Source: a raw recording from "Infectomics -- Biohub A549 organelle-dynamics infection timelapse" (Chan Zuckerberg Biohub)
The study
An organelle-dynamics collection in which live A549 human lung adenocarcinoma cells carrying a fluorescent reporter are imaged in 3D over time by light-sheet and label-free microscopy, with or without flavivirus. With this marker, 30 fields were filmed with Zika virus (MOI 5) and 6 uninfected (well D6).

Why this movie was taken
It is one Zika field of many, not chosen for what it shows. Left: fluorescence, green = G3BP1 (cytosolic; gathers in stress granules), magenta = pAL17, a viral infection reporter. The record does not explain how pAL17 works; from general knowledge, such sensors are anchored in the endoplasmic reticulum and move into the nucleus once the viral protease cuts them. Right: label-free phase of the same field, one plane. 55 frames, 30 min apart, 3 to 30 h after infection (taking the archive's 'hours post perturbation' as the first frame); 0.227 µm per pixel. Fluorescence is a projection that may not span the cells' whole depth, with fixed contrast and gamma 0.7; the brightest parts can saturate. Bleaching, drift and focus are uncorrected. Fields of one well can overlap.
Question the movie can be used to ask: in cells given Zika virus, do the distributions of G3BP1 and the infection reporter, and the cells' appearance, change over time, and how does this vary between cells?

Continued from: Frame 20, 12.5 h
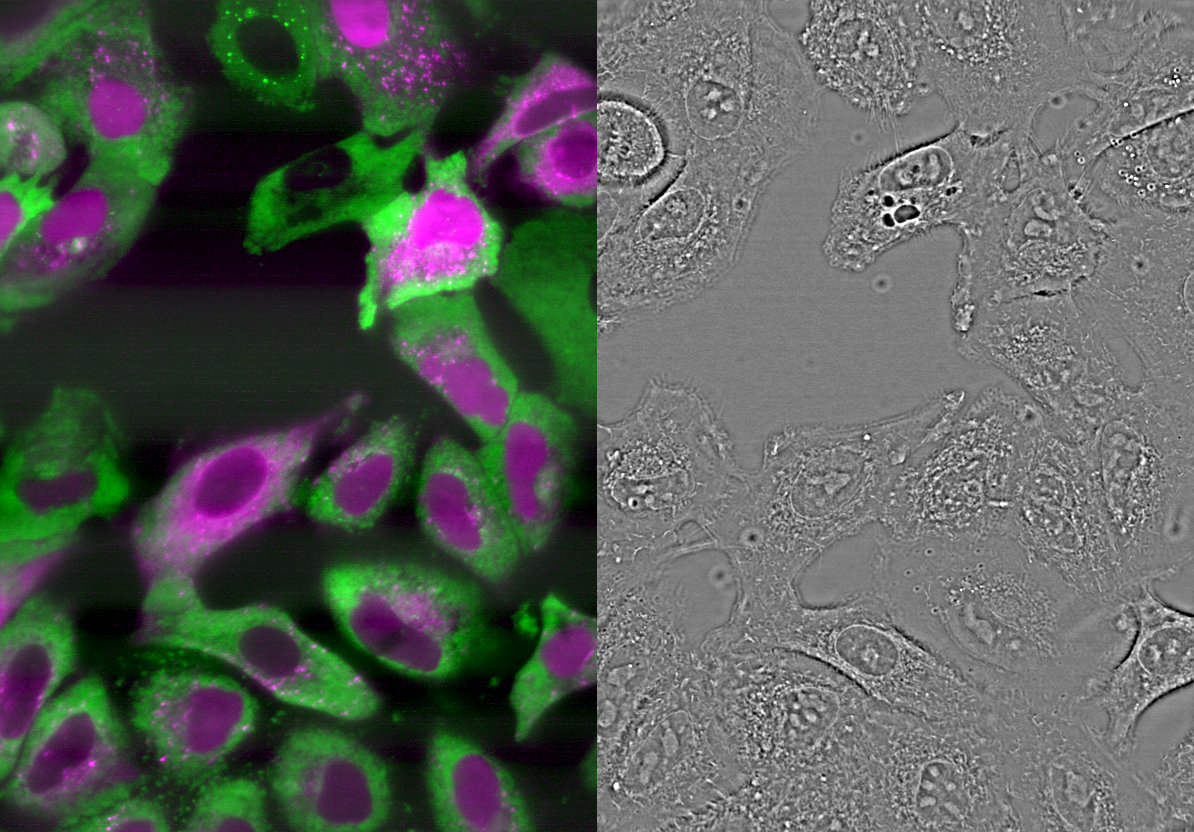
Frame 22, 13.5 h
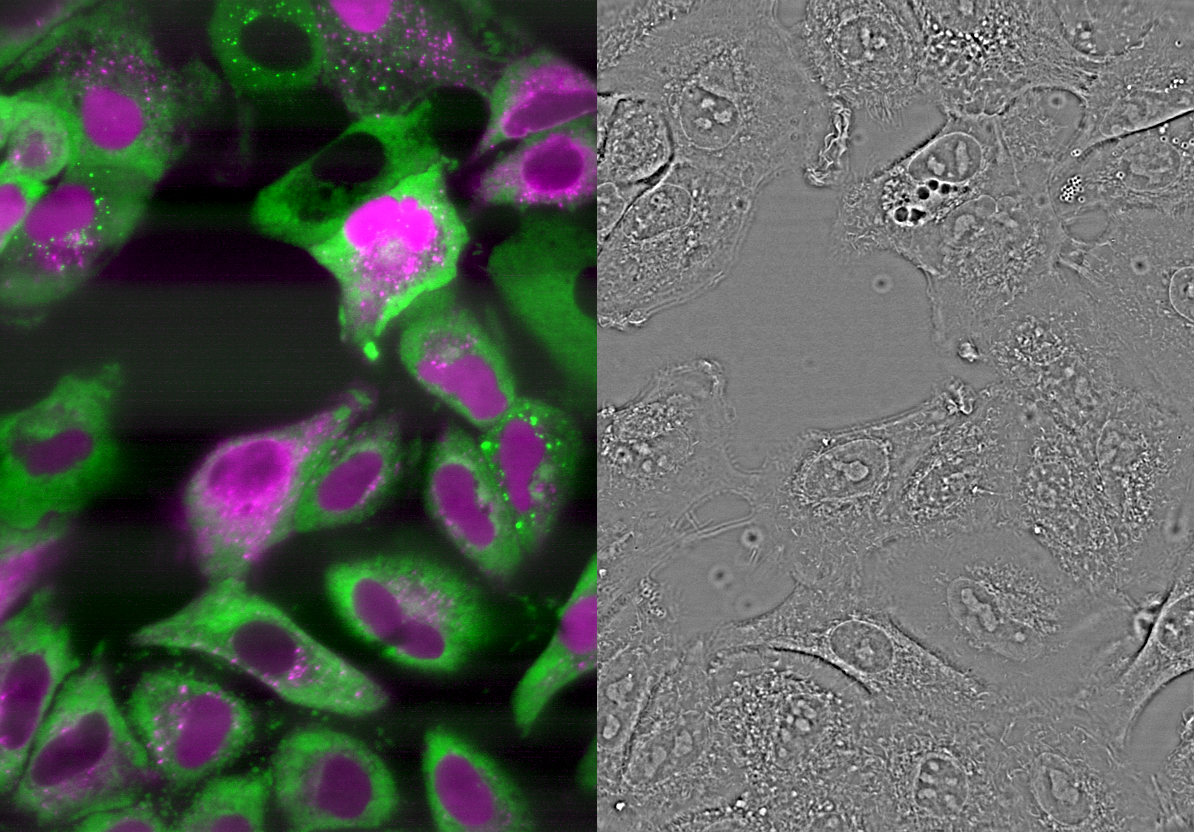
The stress-granule response spreads to another cell that expresses pAL17. The cell just beyond the young daughters has smooth G3BP1 at 12.5 h, then discrete cytoplasmic foci at 13 h that persist at 13.5 h, while its diffuse G3BP1 looks dimmer, as expected if soluble protein condenses. The left-hand cell's scattered foci, which had faded at 12.5 h, return at 13 h, so granules there assemble in bouts. In both, nuclear pAL17 was already well above cytoplasmic pAL17 before granules appeared. That order suggests viral protein synthesis first and sensing later, perhaps by PKR, and explains why no reporter jump marks granule onset. Touching neighbours stay smooth, which favours a trigger inside each cell over stress across the culture. The first responder keeps its granules.

A filled nucleus does not by itself predict granules: the large upper-left cell, at about 3.5 times its cytoplasmic reporter, keeps smooth G3BP1.

The pAL17-bright cell at the upper right keeps an intensely filled nucleus, now more deeply lobed, while its trailing process retracts. The central bright cell compacts and its nucleus looks less dark, perhaps from overlying ER again. The rounded small upper-left cell flattens by 13.5 h, consistent with leaving mitosis, though separate daughters are not clear.

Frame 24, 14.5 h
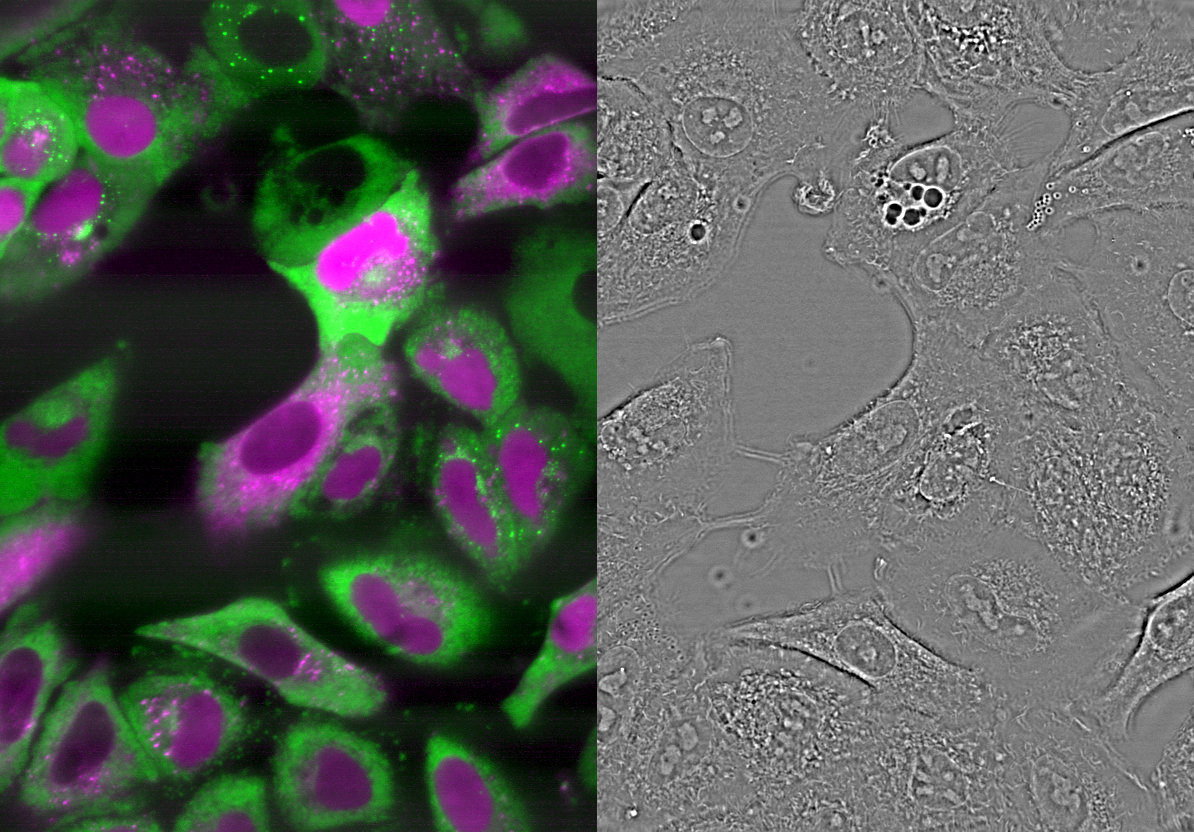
Stress-granule formation keeps spreading cell by cell. The right-hand young daughter, touching the 13 h responder, has smooth G3BP1 at 13.5 h but many fine cytoplasmic foci at 14 h that persist at 14.5 h. The small upper-left cell also shows perinuclear foci by 14.5 h. The daughter's nucleus had filled with pAL17 one to two hours before its foci, the same order as in the earlier responders. Staggered onset still fits each cell crossing its own threshold as viral RNA accumulates, although two adjacent responders leave room for a shared local stress.

G3BP1 also starts to gather in nuclear hollows. In the left-hand cell a compact perinuclear mass replaces most scattered foci, and the cell at the left edge shows a paler pool cupped by its nucleus before any foci. In other work, Zika packs ER into a perinuclear compartment that bends the nucleus into a bean shape [PMC8699624], and G3BP1 colocalizes with viral double-stranded RNA there [PMC6613768]; these pools are probably that compartment.

The first responder's old partner forms no foci, but its vacuole-like bodies enlarge, suggesting a separate endolysosomal disturbance. The central bright cell stretches until it meets the cell above, and its nucleus darkens again, supporting overlying ER as the cause of its earlier brightening.

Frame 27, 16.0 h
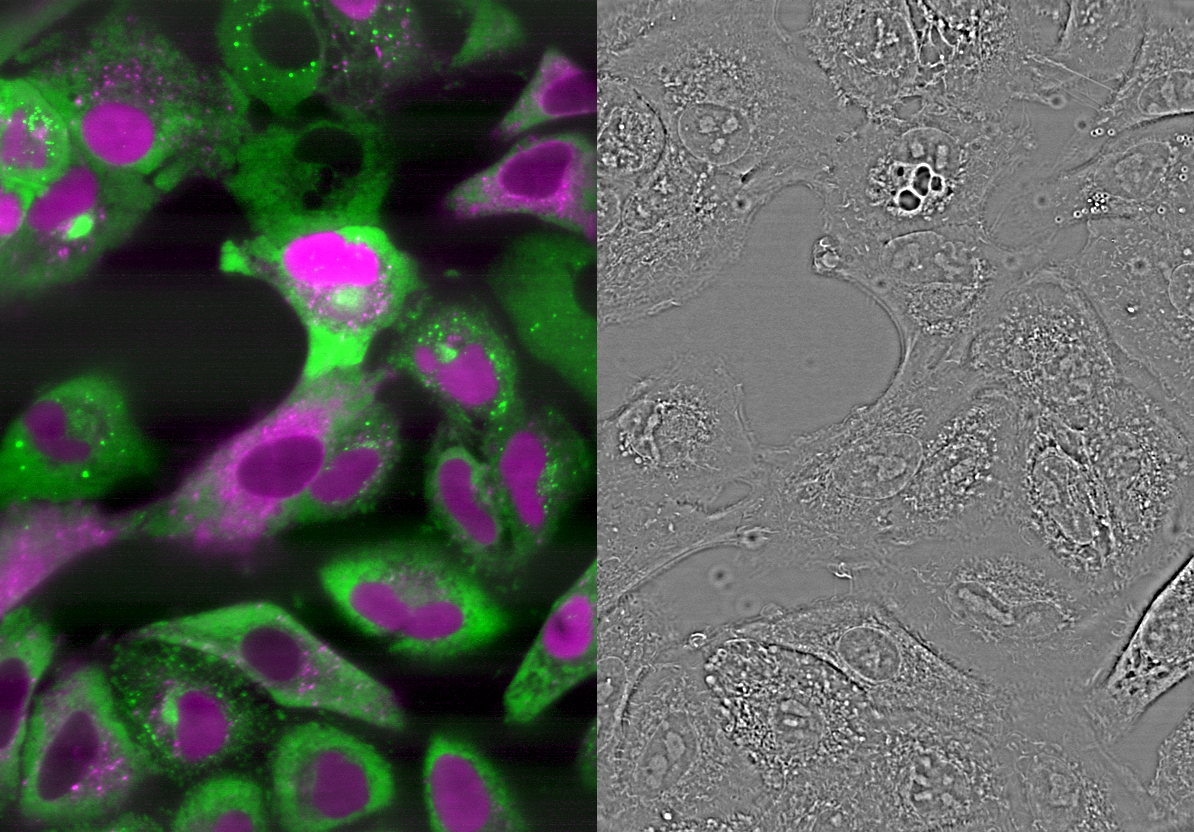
The stress-granule response now accelerates across the culture. In the lobed-nucleus cell beside the intensely pAL17-positive cell, a G3BP1 pool fills the nuclear hollow by 14.5–15 h and scattered foci are clear by 15 h. By 15.5 h foci appear in the small cell under the central bright cell and the pAL17-poor right-edge cell. The left-edge cell forms foci at 16 h, an hour or more after its pool, so pools do not have to be built from fused granules; recruitment of G3BP1 to viral replication membranes fits better. In the coarse lower-left cell, diffuse G3BP1 dims as fine foci multiply, a pool appears beside the nucleus, pAL17 puncta fade and its cytoplasm coarsens in phase, suggesting wider endomembrane remodelling.

Apart from the pAL17-poor cells, the responders that can be followed all had pAL17-filled nuclei before their foci, and the cells whose nuclei stay dim, the central bright cell and the slender lower cell, have none. That ties the response to infection more strongly than timing alone.

Foci fade in one of the two adjacent responders, so condensation is reversible. The intensely nuclear pAL17 cell shows a mass but no clear granules, and the vacuolated partner shows neither.

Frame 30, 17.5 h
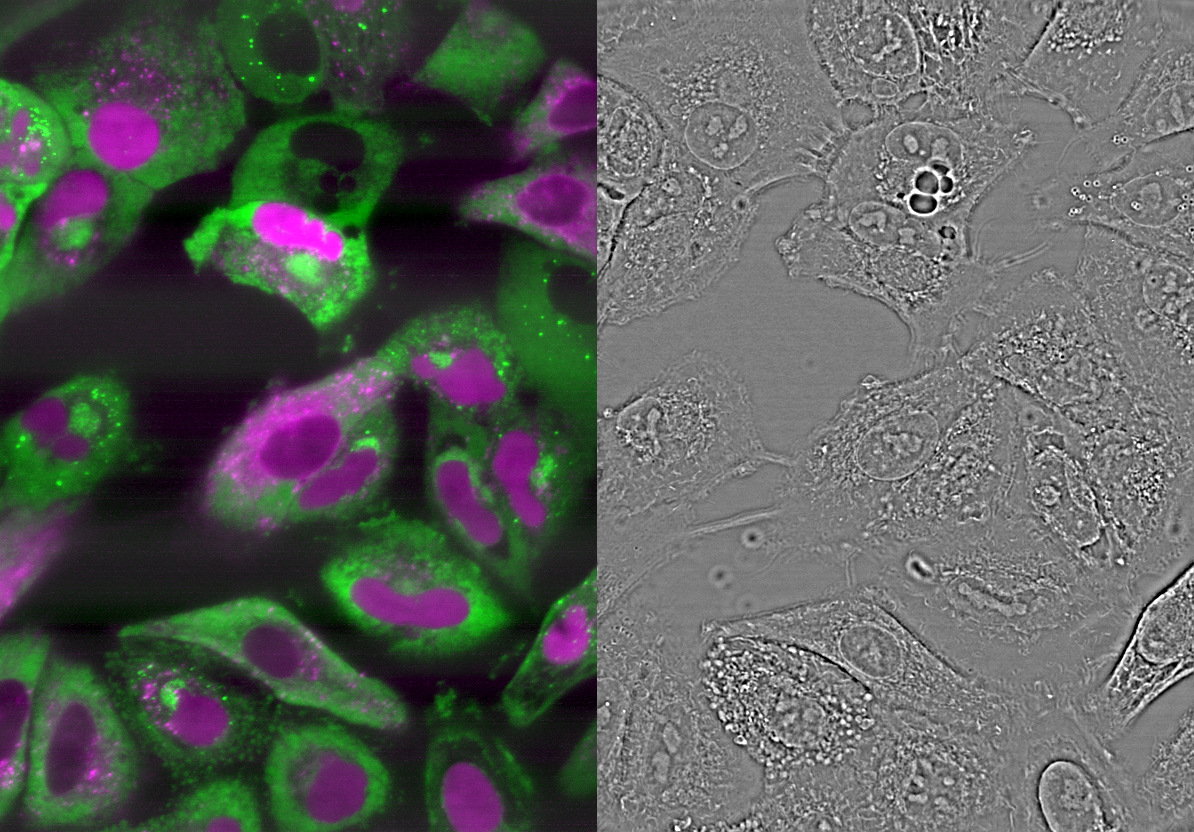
G3BP1 increasingly sits in nuclear hollows, while new granules still form. The right-hand member of the adjacent responder pair clusters its foci beside its nucleus by 16.5 h, the small cell under the central bright cell gathers G3BP1 along its nuclear dent, and the left-edge cell builds a broader mass between its nuclear lobes. Zika replication membranes probably cause the dents and recruit G3BP1, as in other infected cells; granules transported toward the centrosome could look similar. The left-hand cell's compact mass loosens, so these pools are dynamic.

Two more cells with filled nuclei respond. The slender right-edge cell forms foci at 16.5 h. At the bottom right, one cell's perinuclear G3BP1 thins into strands and patches gather at its margin from 17 h; this probably redistributes G3BP1 early in the same response, although injury is possible.

The intensely nuclear pAL17 cell releases the central bright cell by 17 h and spreads a ruffling edge, still motile despite its mass and lobed nucleus. Scattered granules persist in the first responder; its vacuolated partner contracts without foci. The coarse lower-left cell fills with larger vesicles in phase, while pAL17 puncta reappear around its G3BP1 mass, so their earlier loss was temporary.

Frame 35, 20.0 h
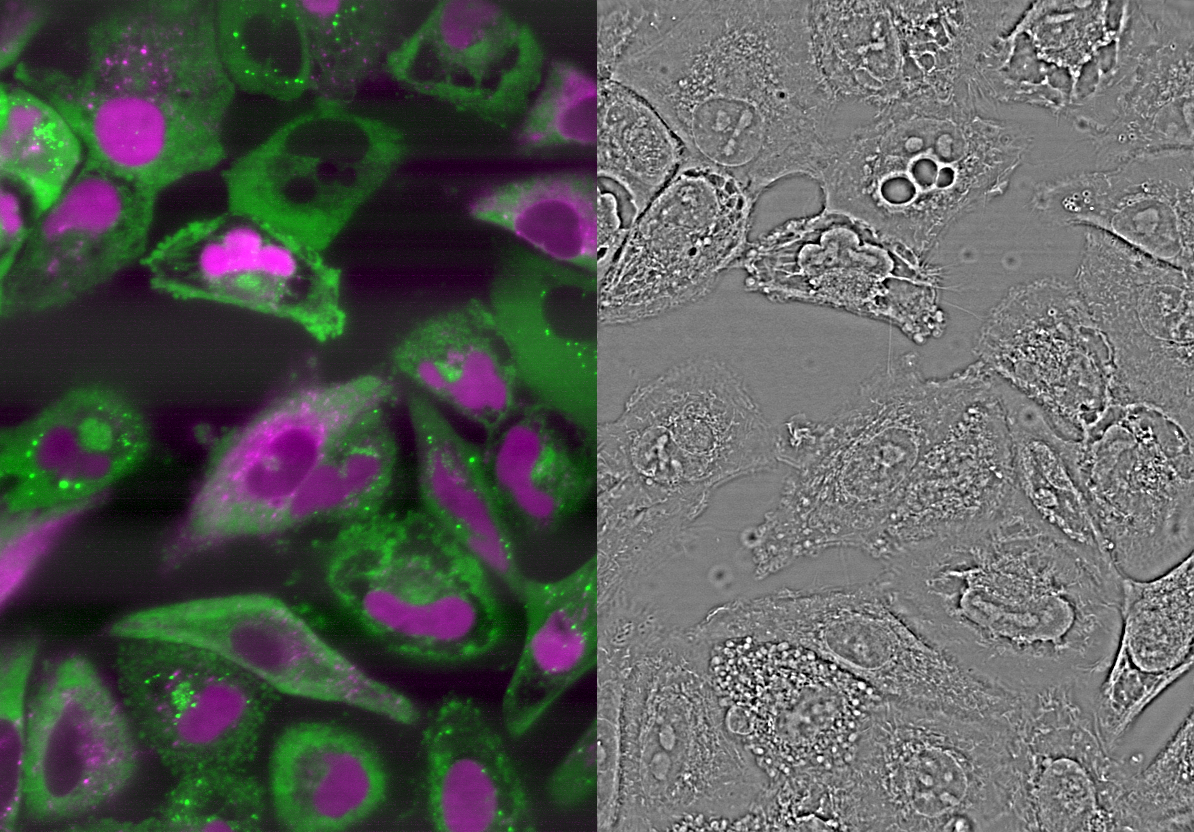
A new phase begins: several cells now show large-scale vacuolation as well as remodelled G3BP1. In the intensely nuclear pAL17 cell, large G3BP1-free vacuoles swell beside the nucleus from 18.5 to 19 h. By 20 h many smaller spaces separate strands of cytoplasm, the nucleus is deeply lobed and its perinuclear G3BP1 mass is fainter. The crescent-nucleus cell below the central pair first clumps its G3BP1 coarsely at 18.5 h, then vacuolates at the periphery by 19.5–20 h, as does the top-right cell. Zika infection in other work causes extensive ER-derived vacuoles and paraptosis-like death [PMC6971992]; that is the likely mechanism here, though endolysosomal swelling is possible. These cells remain attached, so death is not shown.

Granules become prominent in the bottom-right cell from 18 h, where they replace the thin perinuclear strands, so its earlier change led into a stress-granule response.

The G3BP1 pools loosen elsewhere: the left-hand cell's mass pales until it is barely visible by 20 h and its granules are gone, the crescent under the central bright cell disperses, and the coarse lower-left cell's mass breaks into foci as its vesicles enlarge. In the left-edge cell granules coarsen, then shrink, around a persistent mass. The central bright cell keeps a dark nucleus.

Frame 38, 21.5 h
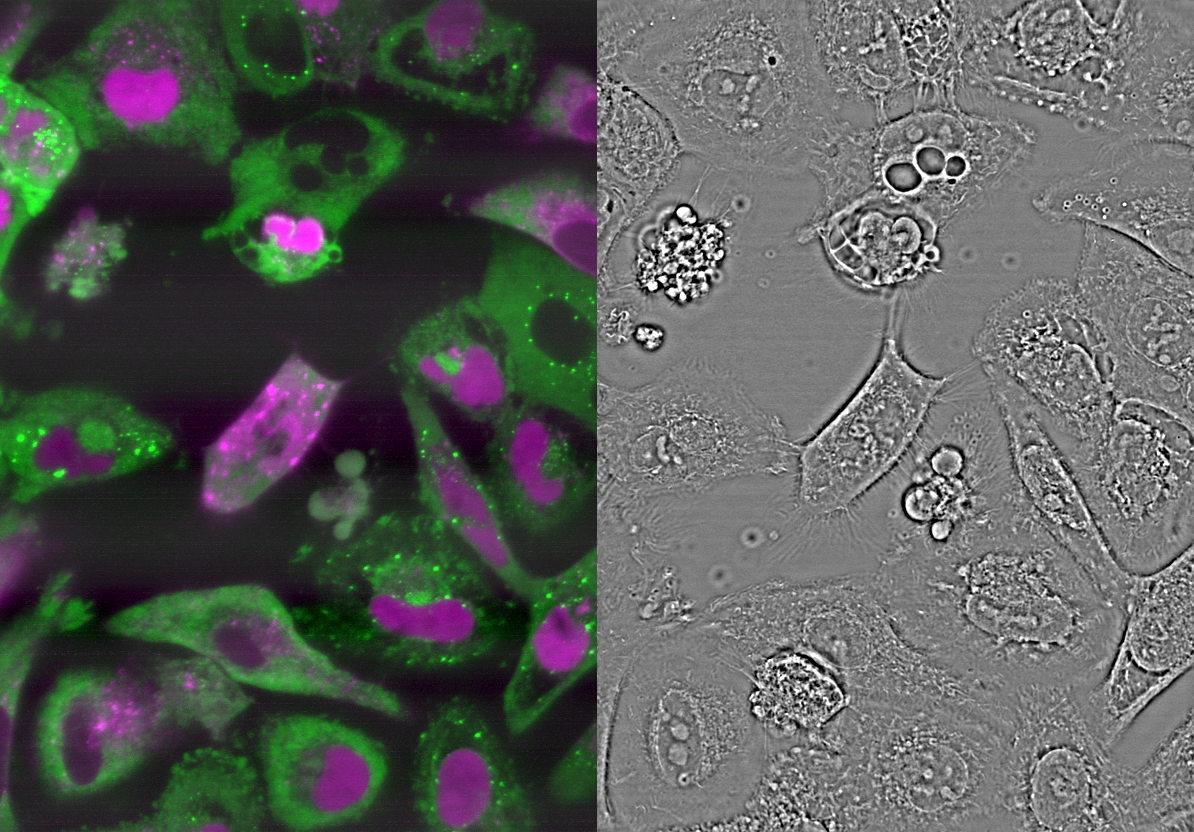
The infected culture now starts losing cells, abruptly. Three cells still spread at 20.5 h have collapsed by 21 h: the coarse lower-left cell, the small cell under the central bright cell, and the left-hand cell, one of the first granule formers, whose foci and pool had faded before it died. All three had pAL17-filled nuclei. Shrinkage, blisters and clustered fragments suggest apoptosis, which is known in Zika-infected cells, rather than pure paraptosis. By 21.5 h the coarse cell has lost its compact nuclear pAL17 and most G3BP1, probably through a ruptured membrane.

The intensely nuclear pAL17 cell blebs at 20.5 h, vacuolates widely at 21 h, then contracts into a compact body with a smaller, lobed nucleus, possibly starting to die. Its perinuclear G3BP1 mass brightens first.

The central bright cell, still without granules or nuclear filling, reaches it at 21 h, then recoils and shortens. By 21.5 h its nuclear outline has gone and pAL17 lies in coarse scattered puncta, consistent with mitotic entry.

Vacuolation does not dictate immediate death: the top-right cell and the crescent-nucleus cell below the central pair stay attached, the latter regaining scattered foci.

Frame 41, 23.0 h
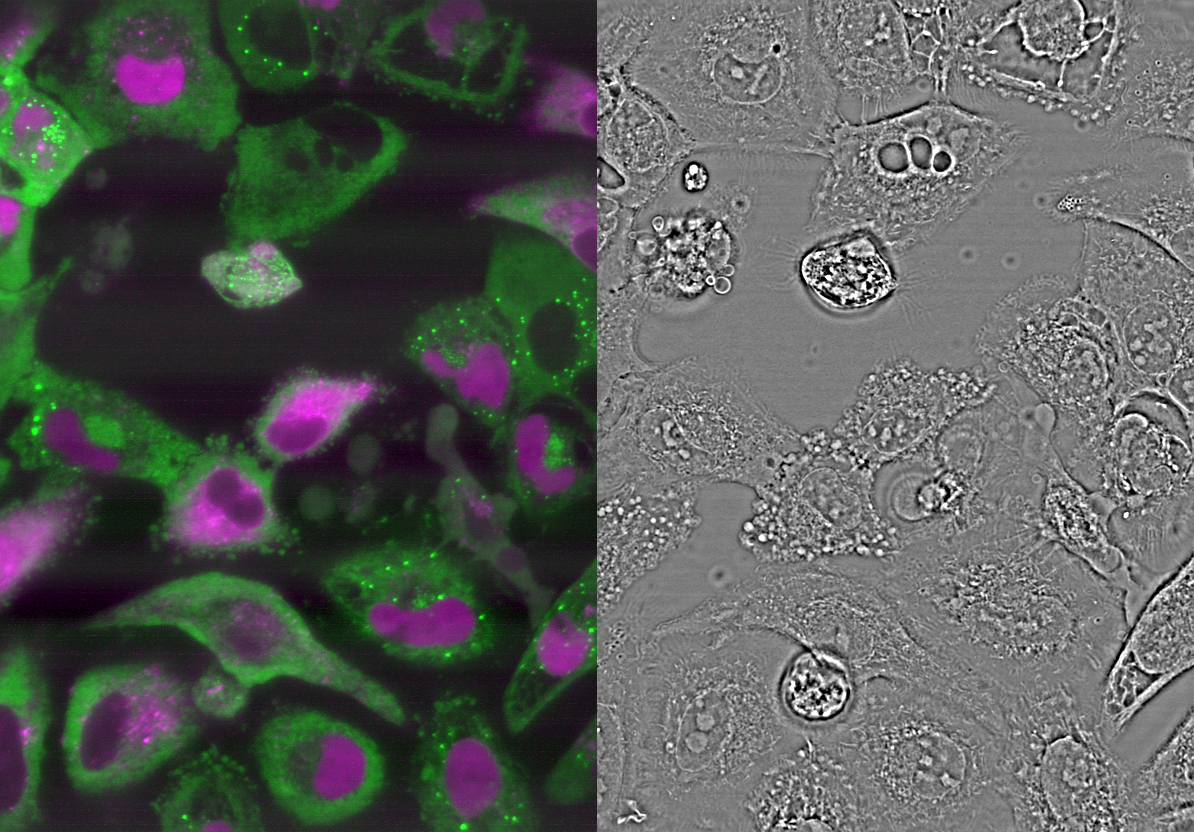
The central bright cell divides while infected neighbours keep dying. By 22 h two blebbing daughters replace it, and by 22.5 h they spread with clear nuclei and no G3BP1 foci. pAL17 still concentrates outside the daughters' nuclei an hour later, as in dividing cells of uninfected fields, which supports largely uncleaved, ER-retained reporter and little or no viral protease activity.

The intensely nuclear pAL17 cell fragments at 22 h, then becomes a shrunken remnant that keeps only a small pAL17-bright body, probably a condensed piece of nucleus, consistent with death. Its vacuolated neighbour survives without foci. The slender granule-bearing daughter at the right dims by 22.5 h, then abruptly loses most G3BP1 and nuclear pAL17 and swells into blisters by 23 h, suggesting membrane rupture.

In the large upper-left cell, whose nucleus has been filled for hours without granules, the nucleus becomes concave by 22 h, facing the region of its pAL17 puncta. A perinuclear replication compartment probably presses on it, so infection can advance this far without a visible stress-granule response.

The lobed-nucleus cell's G3BP1 pool dims sharply between 22.5 and 23 h as small foci become prominent, perhaps redistributing pooled protein; the left-edge cell retains its mass.

